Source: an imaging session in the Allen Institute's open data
# Two groups of somatostatin-labelled cells trade places when flashed pictures give way to a film

For an hour, five of the seven inhibitory neurons imaged in this patch of mouse visual cortex barely stirred. Photographs flashed on the screen thousands of times and usually drew only small, slow responses from them. Then a film began. Within 30 seconds, while the mouse stood still, each of the five had exceeded its highest activity of the whole preceding hour. The other two neurons went the opposite way. They had answered the flashes briskly and had been active even in front of a blank screen, but during the film they fell largely quiet.

All seven carried the same genetic label, which marks somatostatin (Sst) interneurons. Yet the same two cells stood apart in response speed, in their reaction to running and in the fluctuations they shared. I call them the fast cells, A and B, and the other five the slow cells. The names describe how seven neurons behaved in one mouse; they are not established cell types.

## The circuit and the experiment

Other work has shown that Sst interneurons collect excitation from nearby pyramidal neurons and return inhibition, largely to pyramidal dendrites. They also inhibit two other major interneuron classes, parvalbumin cells and VIP cells, and are inhibited by VIP cells in turn. The excitatory synapses they receive facilitate, meaning that they strengthen during a train of spikes. In mouse somatosensory cortex, the fifth spike of a rapid train produced a potential about nine times the first in Sst cells, with no such growth in parvalbumin cells (Pala and Petersen, 2015). The classic Sst cell is thus a brake that engages when local activity persists.

The cells here lay 290 µm deep in primary visual cortex, roughly where layer 2/3 meets layer 4. They expressed the calcium indicator GCaMP6f and were imaged 31 times a second in a six-month-old male mouse, head-fixed on a running disc. The mouse had been trained to report picture changes, but on this day it only watched and earned no reward. It had met these eight photographs in just one earlier session.

A picture appeared for 250 ms every 750 ms and repeated, typically a dozen times, before another replaced it. The hour held 351 such changes and 172 omitted flashes. Five minutes of grey screen came before and after, and ten passes of a 30-second film ended the session.

Activity is given as percent change in fluorescence from rest (ΔF/F), with the glow of the surrounding tissue subtracted. Resting fluorescence included much background light, so sizes compare better within a cell than between cells.

## The film recruits five cells and quiets two

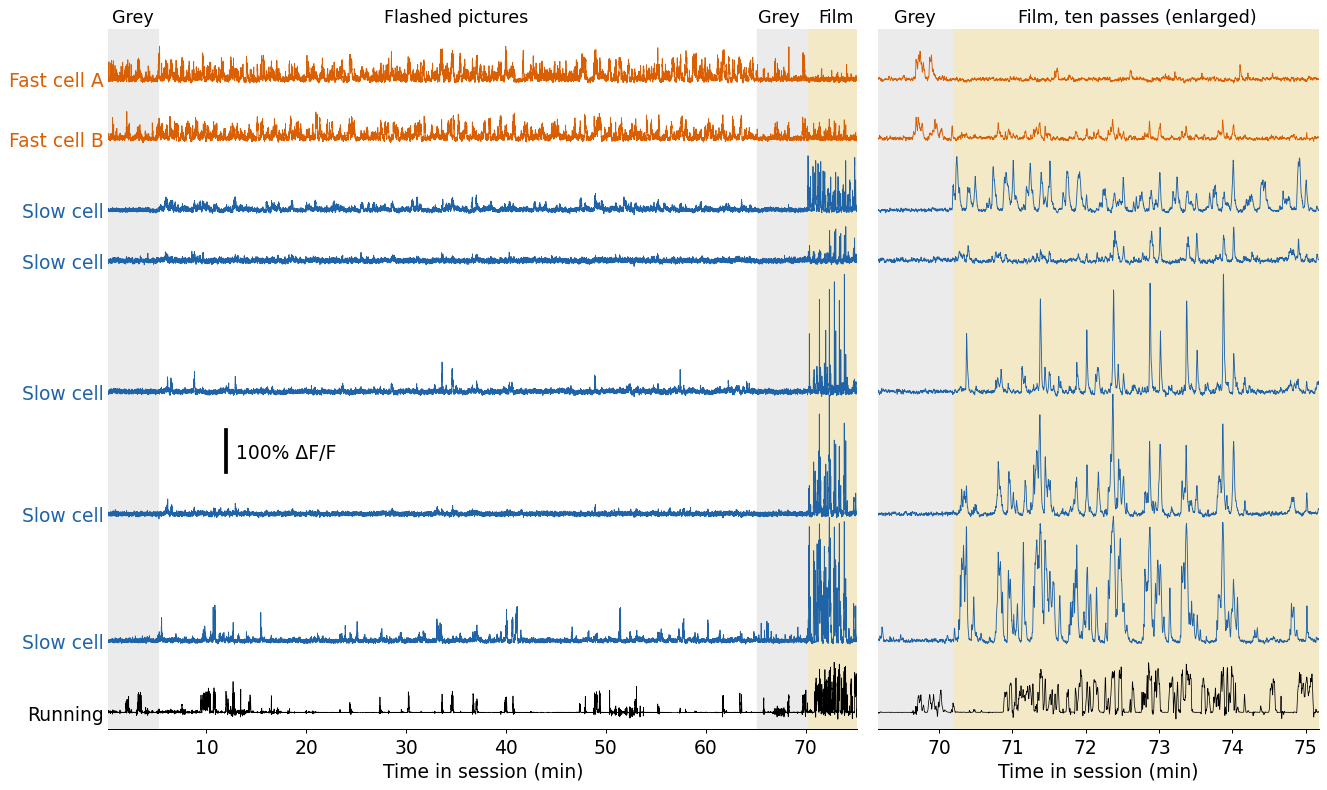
The slow cells averaged 0.7–3.0% during the flashed pictures and 5–51% during the film, a rise of 7- to 31-fold. Pictures filled only a third of the time, so peaks make a fairer comparison. The slow cells reached 5–18% for their best picture and 39–183% at their best film moment, chosen from the other passes. That is still a factor of 4 to 25. Their activity followed the film's content: time courses correlated at 0.43–0.65 between passes, against at most 0.22 for passes shifted in time.

The fast cells lost activity. Cell A fell from 9.1% during the pictures to 0.6% during the film, and cell B from 7.9% to 3.5%. Most of B's remainder was probably borrowed light, because it overlapped a slow cell whose film response it copied at about one-sixth the size.

The obvious rival is arousal, since the mouse ran for 57% of the film and only 7% of the picture hour. But with the mouse still and the pupil in the same size range, the slow cells remained roughly 3 to 13 times more active in the film. The switch also came on the first pass, before sustained running began, though the pupil was already wide. Nor had cell A drifted out of focus. It was active seconds before the film, and when the film ended it produced a burst of 79%, as large as any it gave to the pictures.

One candidate mechanism for the slow cells is facilitation, since moving scenes can keep pyramidal cells firing for seconds rather than a quarter of a second. Simple accumulation of the calcium signal, which decayed with a time constant of 0.24–0.5 s, would explain only about two- to threefold. The indicator exaggerates high firing rates, however, so the ratios are not ratios of spikes. The film also offered motion and far more scenes, and either could matter as much as duration.

It is tempting to suppose that the slow cells silence the fast ones. One observation argues against that as the whole story. In lulls of the film, when all five slow cells were quiet and the mouse was running, cell A reached only 3%, against 18% when running before a grey screen. Whatever held it down was broader or longer lasting than the bursts of these five neighbours.

## Fast cells mark a picture's arrival; slow cells keep going while it lasts

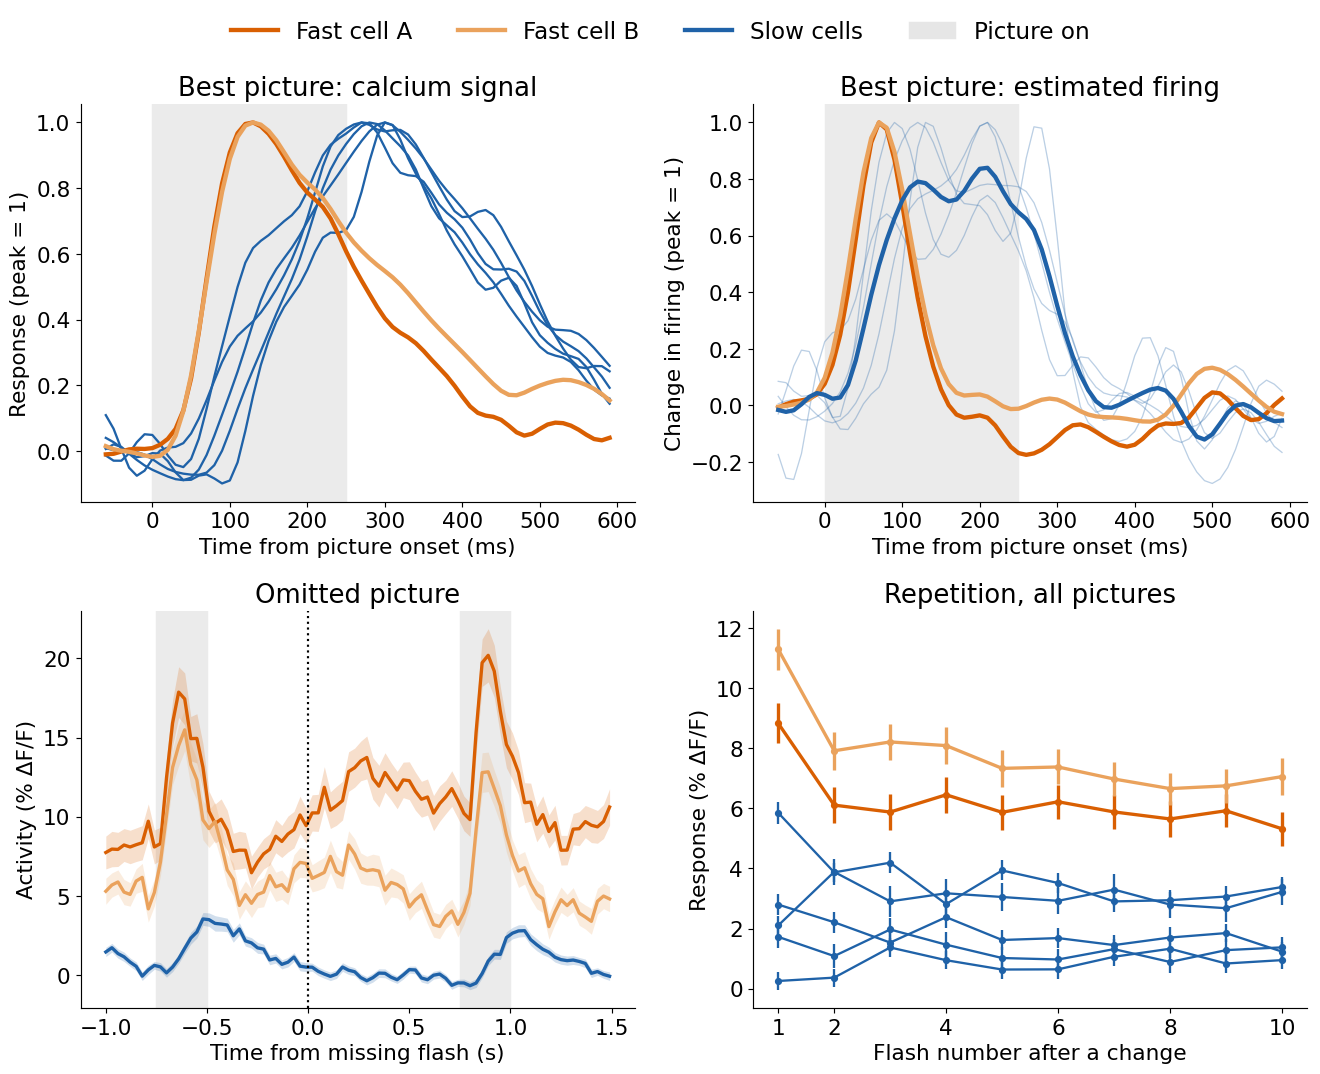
Both fast cells reached half of their response 70 ms after their best picture appeared. They peaked at 130 ms and were already declining while the picture was still on (upper left). The slow cells reached half height at 115–195 ms and peaked at 270–300 ms, just after the picture had vanished.

Calcium accumulates while a cell fires, so that late peak roughly marks the end of firing. With the signal's decay allowed for (upper right), the fast cells gave one brief burst, from about 40 to 110 ms. The slow cells joined in at 60–110 ms and carried on until 250–300 ms. The groups thus differed less in when they started than in when they stopped.

Every cell distinguished among the pictures far better than shuffled labels allowed. Only one or two of the eight pictures drove any cell above half of its best response. The fast cells had unrelated preferences, whereas four of the five slow cells favoured the same photograph, although in one of those the response was very faint.

Sst cells are known to respond late to small stimuli and early to large ones (El-Boustani and Sur, 2014), so speed might merely reflect how well a picture suits a cell. But the fast cells reached half height in 50–85 ms for each of their four best pictures, weak responses included. Speed seems to belong to the cell. A plausible cause is excitation that starts strong and quickly fades in fast cells but is sustained in slow cells. Only two slow cells showed the build-up within a flash that facilitation would predict.

## One fast cell rises when a picture fails to appear

When a flash was omitted, the slow cells simply sank to rest (lower left, where blue is their average). Cell A rose until about 0.3 s after the missing flash and then sagged slightly. Between 0.3 and 0.7 s it averaged 12.0%, compared with 8.6% at the same delay after the preceding real flash. The difference was 3.4 ± 0.8 percentage points (mean and standard error, 171 omissions), and it was unchanged when the mouse stood still. Cell B showed no such excess.

In this task, ramping through omissions is a known signature of VIP cells viewing familiar pictures (Garrett and colleagues, 2020). It is less expected in an Sst cell, which VIP cells should suppress.

The rise is probably not a surprise signal. Cell A began climbing about a quarter of a second before flashes in general, gaining 1.3 points on average, and an omission let the climb continue. The ramp was present in the first five minutes and changed little over the hour. No cell's response to the next picture was enlarged; cell A merely started from a higher level. Electrical recordings in this task likewise found that visual cortical firing ramps through omissions without interruption (Nitzan and Buzsáki, 2025).

Cell A's activity during the gap also depended on which picture had been repeating, ranging from 4% to 21%, and the excess was absent after its best picture. My guess is a picture-specific after-effect: each flash excites the cell and then inhibits it, and it rebounds. The rebound would have to overshoot, because in the still mouse the cell stood at 9% during omissions and under 2% during prolonged grey.

## Repetition weakens responses within a second, and only in some cells

Averaged over all pictures, four cells responded 1.5–1.8 times more strongly to a newly changed picture than to its sixth to tenth showings (lower right). Cell A dropped from 8.8% to 5.8% and cell B from 11.3% to 7.0%. Two slow cells dropped by a similar proportion. In the three strongest of these cells, most of the loss had occurred by the second flash. The advantage of a new picture thus needs neither a reward nor a lick. It is probably inherited from picture-specific adaptation in the excitatory neurons that drive these cells.

For their favourite pictures, the fast cells did not actually reach lower peaks on repetition. The signal built up between flashes, partly as lingering calcium, and each flash added less to a higher floor.

Adaptation did not follow the division into fast and slow. The remaining three slow cells showed no reliable decline, and one grew from 4.5% to 7.1% for its two favourite pictures, though a minority of large responses carried that average. Both depressing and sensitizing Sst cells have been reported in visual cortex (Heintz and colleagues, 2022).

Over the hour, one slow cell lost about 40% of its response to favourite pictures between the first and last quarters. The decline survived allowance for running, pupil size and gaze. Cell A and another slow cell were stable, and falls of 20–60% in the other four were less certain. The fading cell responded vigorously to the film minutes later, which points to habituation of its input rather than a failing cell or bleaching.

## Running drives fast cells without a picture, while slow cells need something to see

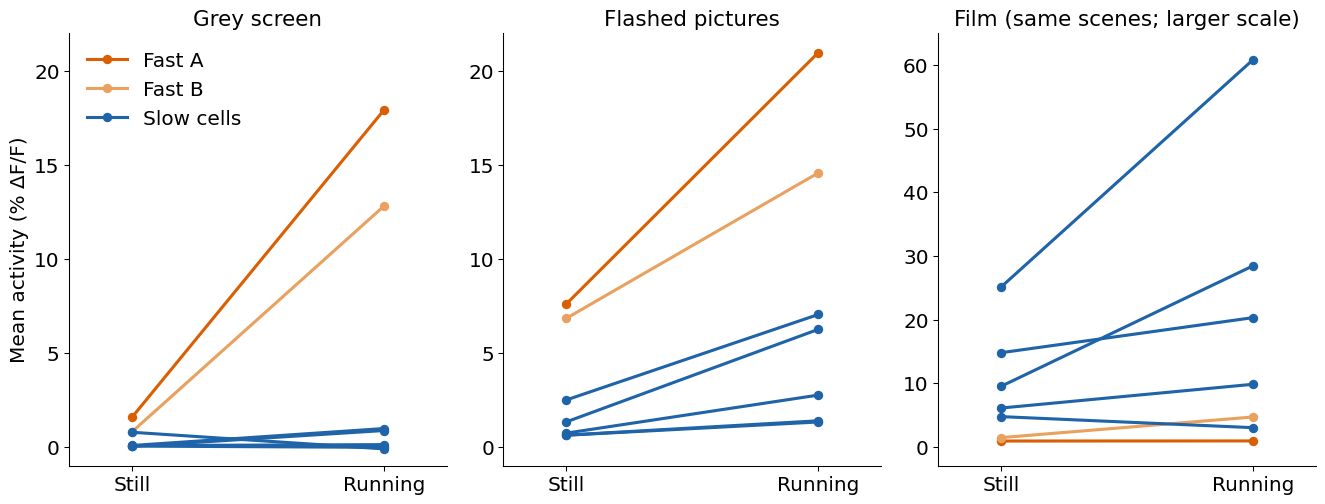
In front of the grey screen, running raised cell A from 1.6% to 17.9% and cell B from 0.8% to 12.8%. This rests on little more than a minute of running, but it appeared in both grey periods, an hour apart. Cell A's response faded to about 6% once a bout had lasted 15 seconds. No slow cell changed by more than about one percentage point. Brain movement is an unlikely cause, since slow cells within 20 µm of cell B stayed flat. A wide pupil in a fully still mouse was not enough either, leaving the fast cells at 1–3%.

During the pictures, all seven cells averaged two to five times more activity when the mouse ran. The size of individual flash responses, though, was tied more closely to arousal than to locomotion. With both considered together, a wider pupil predicted larger responses in five cells, and running added a reliable effect in only one or two.

During the film the grey-screen pattern reversed. Compared at the same scenes, running raised one slow cell from 25% to 61% and another from 10% to 28%; allowing for gaze and pupil trimmed these gains by about a sixth. The other three changed less, and less reliably. Three slow cells almost skipped the ninth pass, so even the film did not guarantee a response. Cell B's small rise was probably borrowed light again. Cell A, which running had driven so strongly on grey, sat at 0.9% whether the mouse ran or not.

Earlier studies found that the effect of running on Sst cells depends on what is on the screen (Pakan and colleagues, 2016; Dipoppa and colleagues, 2018). Here that dependence ran in opposite directions in neighbouring cells. One economical explanation is that fast cells rest near firing threshold, where movement-related input alone can activate them. Slow cells would rest far below it, so that the same input shows only when vision has already excited them. The film would additionally have to inhibit cell A or remove its drive.

## The two fast cells fluctuate together

The two fast cells lay about 270 µm apart and preferred different pictures, yet they rose and fell together. On the grey screen their activity correlated at 0.53, and at 0.44 when the mouse was still. After running, pupil size and brain motion were accounted for, 0.30 remained, where chance rarely exceeded 0.09.

During the pictures, unexplained variation in their activity levels correlated at 0.36, or about half that for the flash-evoked rise alone. All ten pairings of a fast with a slow cell fell between −0.07 and 0.08, although the slow cells' faint signals would make coupling hard to see. With less of the surrounding glow removed, those values reached 0.22, and 0.37 for the overlapping pair, while the fast pair's correlation hardly changed.

The slow cells were loosely coupled during the pictures, at −0.04 to 0.33. In the film, four of them shared their departures from the average pass, with correlations of 0.29–0.73 that include the effects of running and gaze. The fifth went its own way, at 0.11 or less, so the slow cells were not a single unit.

The fast pair probably receives a widespread input that reflects the animal's state and is only partly captured by wheel and pupil. The slow cells more likely draw on overlapping pools of local pyramidal neurons. Correlations alone cannot distinguish common input from direct coupling.

## A shift of the eye can reverse a cell's favourite picture

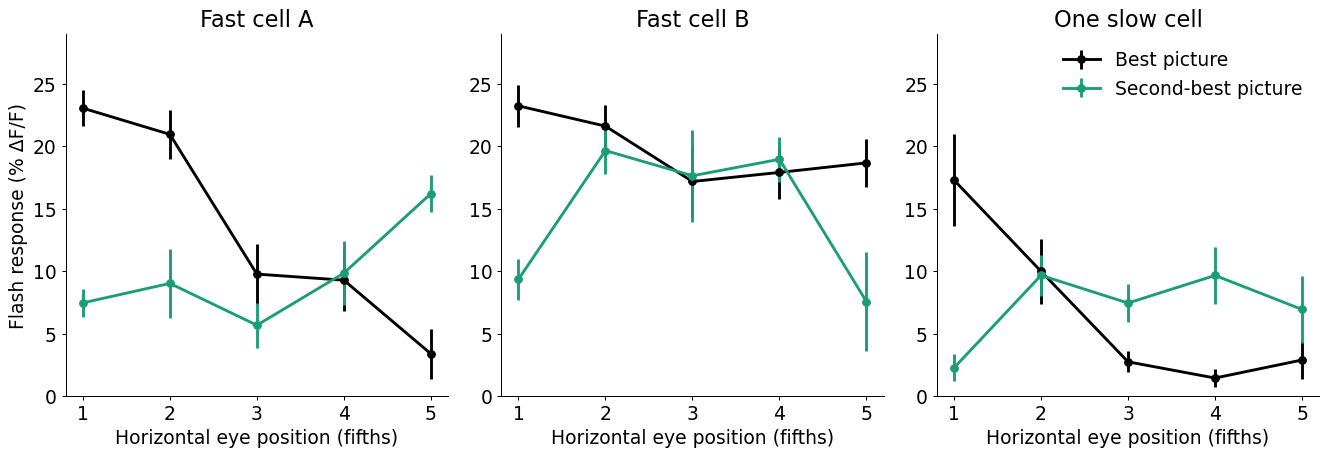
The mouse's eye rested at different horizontal positions, often for many seconds, and this changed what some cells preferred. With the mouse still and the eye in the outermost fifth of its positions on one side, cell A gave 23% to its best picture and 7.5% to its second best. On the other side, those responses were 3.4% and 16%. One slow cell's response to its best picture fell from 17% to 3% across the same range. Cell B answered its second-best picture about twice as strongly at central positions as at either extreme.

A general change in arousal or focus should move the responses to both pictures in the same direction, so it cannot readily produce cell A's reversal. Its dependence on gaze also held within single runs of one picture, which excludes slow drift.

Knowing eye position raised the share of response variance predicted on held-out trials from 21% to 31% in cell A, and from about 10% to about 20% in the slow cell. Time-shifted eye records added almost nothing, and the other five cells gained at most about two points. In the film, eye position accounted for about a quarter of the pass-to-pass variation in four slow cells, at least as much as running did.

The probable mechanism is plain geometry: turning the eye slides a different part of the photograph over the cell's receptive field. Although Sst cells pool many inputs, at least some remain sensitive to where features fall. Part of what looks like unreliability in these cells is probably a consistent response to a shifted retinal image.

## What the two groups might be

The slow cells fit the classic dendrite-targeting Sst neuron, the Martinotti cell: quiet at rest, later to respond and powerfully recruited by sustained stimulation. The fast cells are harder to place. Visual cortex contains faster-spiking, non-Martinotti Sst cells, but in one study those, like parvalbumin basket cells, were most active in quiet, synchronized states, and the putative Martinotti cells preferred running (Bugeon and colleagues, 2022). That does not match the strong running response of the fast cells here.

They might not be Sst cells at all. This mouse line also labels some fast-spiking parvalbumin neurons, 6–10% of labelled cells in most cortical layers and about 3% in layer 2/3 of visual cortex (Hu and colleagues, 2013). Running before a grey screen activates about half of the parvalbumin cells just deeper than these, although it also activates most Sst cells (Dipoppa and colleagues, 2018). Two mislabelled cells among seven would be more than expected, but imaging favours active cells. Only molecular or anatomical identification could decide.

Whatever their identity, the two cells that were busiest during the hour of flashes fell nearly silent during the film. The five that had seemed marginal gave it their largest responses of the session. The film came only once, to an aroused mouse, but it suggests that the kind of visual input decides which of these inhibitory cells are at work.

